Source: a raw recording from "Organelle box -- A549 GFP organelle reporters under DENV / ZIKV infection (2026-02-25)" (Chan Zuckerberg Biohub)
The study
Live A549 human lung adenocarcinoma cells, each well carrying one GFP-tagged organelle marker, were imaged every 6 h on a spinning-disk confocal in Dengue-infected, Zika-infected and two uninfected wells. With this marker there are 9 Dengue, 8 Zika and 17 uninfected fields; fields of one well may overlap and are not independent replicates.

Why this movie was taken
It is one field of the Zika well (D3) in this systematic collection, not chosen for what it shows. Left: GFP-tagged NCLN, an endoplasmic reticulum marker, as a maximum projection that may not span the cells' whole depth (gamma 0.7, fixed contrast; the brightest parts can saturate). Right: label-free phase of the same field, one plane, reconstructed from brightfield. Only 4 frames, at 0, 6, 12 and 18 h after the first; 0.352 µm per pixel in the archive's caption. Virus was added a few hours before filming; exact time and dose are not given. No channel reports which cells are infected. Cells can move, divide or detach unseen between frames. Bleaching, drift and focus are uncorrected.

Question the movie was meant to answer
Over 18 h in a Zika-infected well, do the NCLN signal's distribution or brightness, or the cells' shape, number or appearance in phase, change, and if so in which cells and when?

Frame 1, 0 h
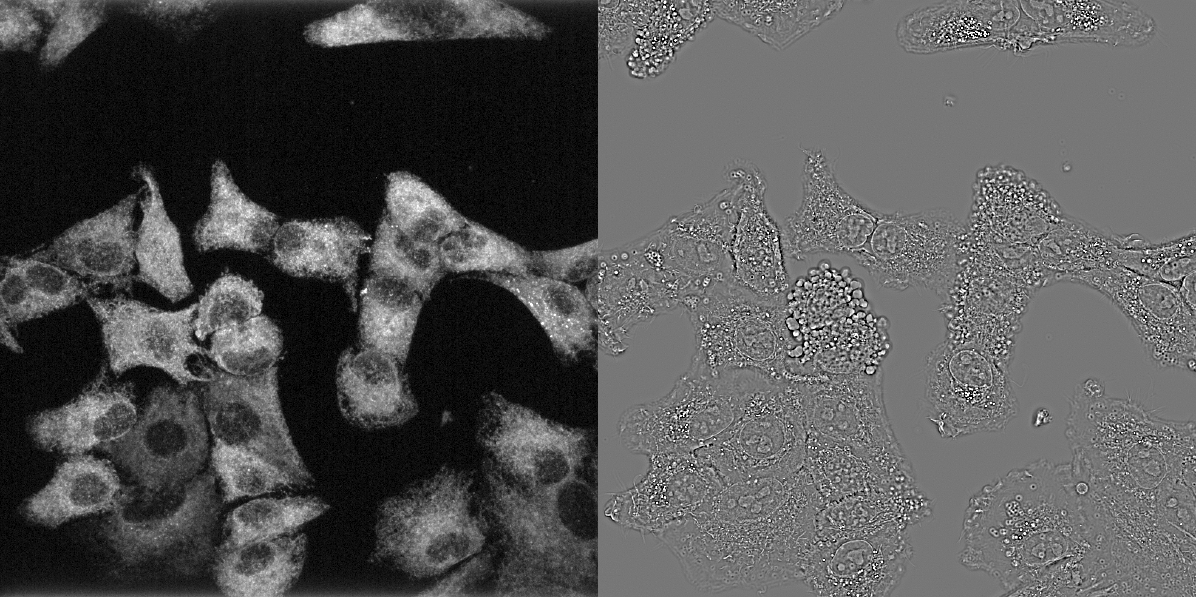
These are A549 lung epithelial cells, in which the endoplasmic reticulum (ER) is continuous from the nuclear envelope to the cell edge. NCLN (nicalin) sits in the ER membrane and, in other work, belongs to a complex that joins the Sec61 translocon to help insert proteins with several membrane spans [PMC7505659]. Zika needs this organelle: its polyprotein is threaded through the ER membrane, its RNA is copied in pockets of that membrane, and new particles bud into the lumen. The experiment asks whether infection gathers, swells or depletes the ER before cells die.

A few hours after virus was added, the ER still looks largely ordinary. NCLN fills the cytoplasm, leaves nuclei dark, rims several of them, and thins to a lacy network in flat margins. It is denser beside some nuclei, but thicker cytoplasm could explain that. Large, spread cells are dimmer than compact ones, through thinness or lower expression. One cell carries bright puncta of unknown nature.

The cells form loose groups with open substrate between them. Two compact neighbours in the central group are covered in phase by coarse, bleb-like spheres, and a cell at the upper edge and the top of the central column carry smaller ones. Cells in the uninfected wells wear the same coats at this time, so they are no sign of infection or death by themselves; surface blebbing of compact, poorly spread cells is a likely reading. Nothing here shows which cells are infected.

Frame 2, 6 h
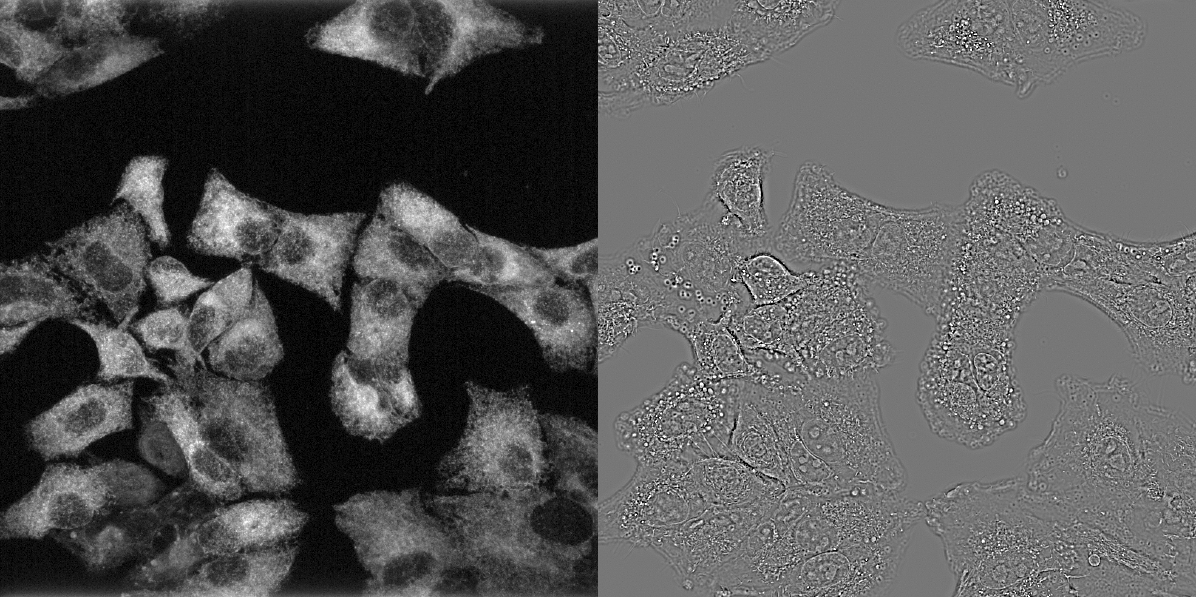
The cells remain attached and motile, and the ER stays continuous in most of them without a field-wide change in brightness. The central pair has flattened: two wedge-shaped cells share a smooth border there, with intact NCLN networks and dark nuclei. The coarse spheres have given way to smaller ones that still dot the pair and project beyond its free edge. Spreading probably takes up much of the blebbed surface without removing it, which argues against a dying pair, though 6 h gaps leave cell identity uncertain.

Beside them, several small, compact cells occupy the area of a larger star-shaped cell, probably through unseen division, migration or retraction.

The clearest ER change is at the free end of the central column. One nucleus lay there before and two lie there now, so the cell has probably divided or been joined by another. NCLN is concentrated beside these nuclei, 2 to 3 times brighter than its surroundings, and thins to a network at the margin. Zika gathers ER near nuclei in other work [PMC10754076], but two closely apposed daughters with thicker cytoplasm would look similar.

A second change lies among the dim, spread cells of the lower left group, where the earlier even reticulum has given way to a compact central patch, round gaps, thin strands and a few faint round NCLN bodies. None of this identifies infection.

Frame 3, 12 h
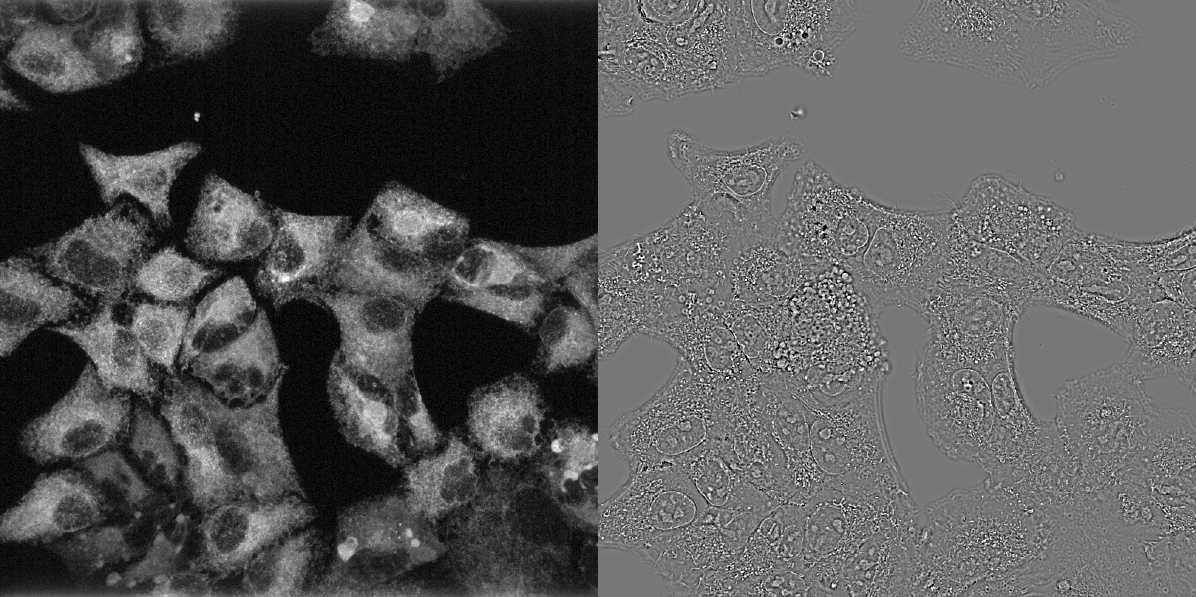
Several cells now gather their ER into a compact mass beside or over the nucleus. At the free end of the column, the NCLN patch noted at 6 h has become a smooth, bounded body of roughly 110 µm², with crescent-shaped dark areas around it and a sparser network outside. Cells in the adjoining upper and right groups show similar masses, so two daughters lying close together no longer explain it well. In Zika-infected HeLa cells, perinuclear ER masses of 50 to 300 µm² hold viral proteins and double-stranded RNA, and the surrounding network thins [PMC10754076]. In four fields from the two uninfected wells, cells at the same time mostly keep an even reticulum and lack comparable smooth masses. A viral effect is therefore probable, although only some cells change and none is shown to be infected.

In the central pair, coarse spheres again cover the cells in phase and extend past the edge of the NCLN signal, so they are probably surface blebs, a coat that uninfected cells also carry. The dark body in the upper cell has the size and place of its nucleus. The smaller dark lobes in the lower cell lie over its nuclear region and may be a lobed nucleus or vacuoles around it.

Bright round NCLN bodies, faint in the lower left cells at 6 h, are now more numerous there and also bright in cells at the lower right. They may be ER whorls, blebs or debris. Most cells remain attached, and the column now touches the lower group, so migration continues without obvious widespread death.

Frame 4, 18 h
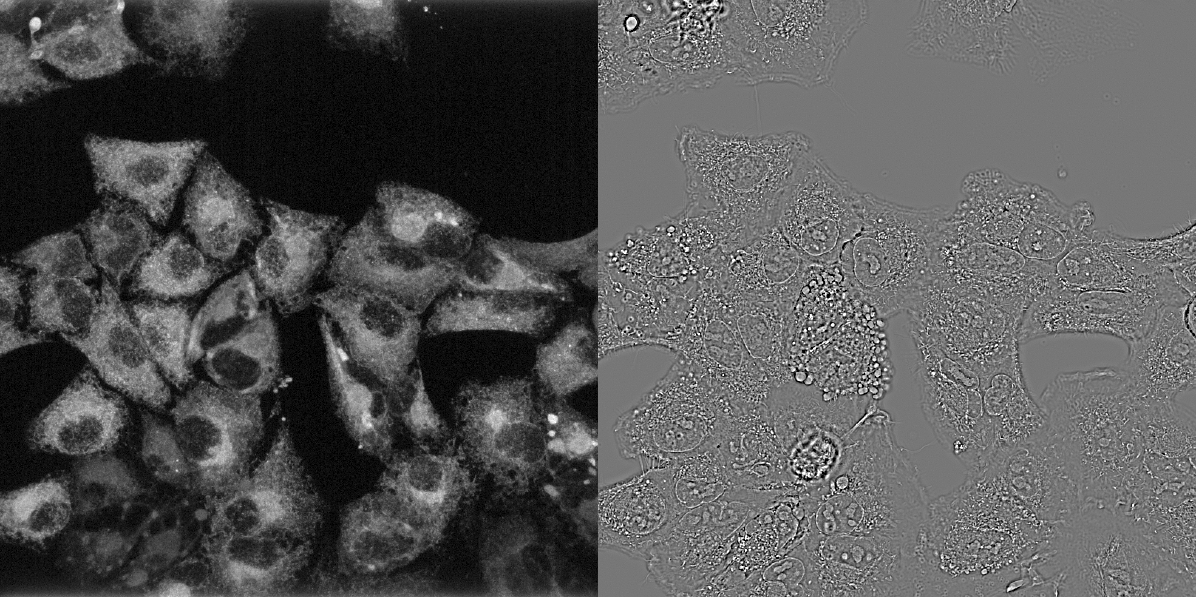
More cells now gather their ER beside the nucleus, so the change seen at 12 h is persisting and spreading. The mass at the free end of the column remains as that cell narrows into a spindle with extra bright NCLN clumps, and the mass in the adjoining upper group also persists. Two lower right cells have joined them: the rounded cell, evenly reticular at 12 h, now has a compact patch of about 50 µm² against its nucleus, and its neighbour has a crescent hugging one side. Their outer networks persist, suggesting redistribution rather than ER loss. Progressive flavivirus replication could produce this. Crowding explains it poorly, because uninfected cells become about as crowded over the same hours and mostly keep an even reticulum, but infection of these particular cells remains unproven.

The central pair stays attached under its coat of spheres, each cell with one large NCLN-free area. The lower is a smooth oval of about 16 by 11 µm and the upper an elongated one of about 19 by 7 µm, so both are most simply the nuclei; only small gaps near the upper tip could be vacuoles. Small bright fragments at the pair's edge are probably shed material.

A rounded, granular body just below the pair in phase may be a dying cell; it overlies part of a third NCLN crescent, in the left group, which is therefore less secure. A second granular cluster has appeared in the upper left group. Damage remains local; most cells stay spread, without severe NCLN loss across the field.

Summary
A549 cells make and fold membrane proteins in a continuous ER, where NCLN works near the Sec61 translocon. Zika is known to translate, replicate and assemble on this same membrane. At 0 h the ER was mostly an ordinary reticulum, thick around nuclei and lacy at margins, while a central pair lay under coarse spheres. By 6 h that pair had flattened under smaller spheres, NCLN was concentrated beside nuclei at the free end of the central column, and dim lower left cells had lost their even network. At 12 h several cells had compact juxtanuclear NCLN masses. At 18 h masses persisted in the column and the adjoining upper group, and two lower right cells had gained a compact patch and a perinuclear crescent.

The rounded granular body seen in phase at 18 h lies over a different crescent, in the left group, almost 100 µm from the lower right patch, so only the left crescent is uncertain. Cells kept moving and the group became more crowded, without widespread detachment.

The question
Yes for NCLN distribution, in a subset of cells: first changes at 6 h, distinct masses at 12 h, and persistence with spread at 18 h. Bright compact patches, counted together with round bodies, numbered 9, 8, 15 and 23 at the four times, against 1 to 9 per frame in four uninfected fields. Those fields become about as crowded but show no comparable smooth juxtanuclear masses.

Mean NCLN brightness over the cells fell about 18%, against 10 to 12% in the uninfected fields. Bleaching, spreading and focus may explain much of this, so a specific loss is not established. Phase shows spheres over the central pair throughout, smaller at 6 h. Similar coats occur on uninfected cells, so they do not report Zika. One rounded, possibly dying body and a second granular cluster appear at 18 h. Most cells remain spread and the cell-covered area does not collapse. The comparison makes a Zika effect on the ER probable, but rests on one Zika well and two uninfected wells, without an infection marker. A neighbouring Zika field with similar masses shares about half of this field and is not independent.

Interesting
1. Several compact NCLN masses, about 50 to 150 µm², sit beside nuclei, some flanked by NCLN-poor zones. They resemble the perinuclear Zika replication compartments of 50 to 300 µm² in HeLa cells, whose formation rises from 16 h after infection [PMC10754076]. ER displaced by another organelle or by changing cell shape remains possible. Their presence is fairly certain, their cause is not. Stain for double-stranded RNA, NS3 and a Golgi marker, then use correlative electron microscopy and score all uninfected fields blind.

2. The central pair keeps a coat of spheres at every time point and stays attached. The spheres lie partly outside the NCLN outline and are probably ER-free surface blebs. The large dark areas inside the cells are probably nuclei, so this pair gives little support for the ER-derived vacuolation known in Zika infection [PMC6971992]; only the smaller gaps remain candidates. Continuity of the pair is only probable. Confocal stacks every few minutes, with nuclear, plasma membrane and luminal ER markers, would settle it.

3. Faint round NCLN bodies appear in lower left cells by 6 h, with brighter ones at the lower right by 12 h and nearby at 18 h. They might be ER whorls, including ones promoted by the GFP tag, or shed fragments. A few similar bodies occur in one uninfected field, so they are not specific to Zika. I have low confidence in their identity. Photobleaching would test continuity with the ER, and antibody to untagged NCLN would test for a tag effect.

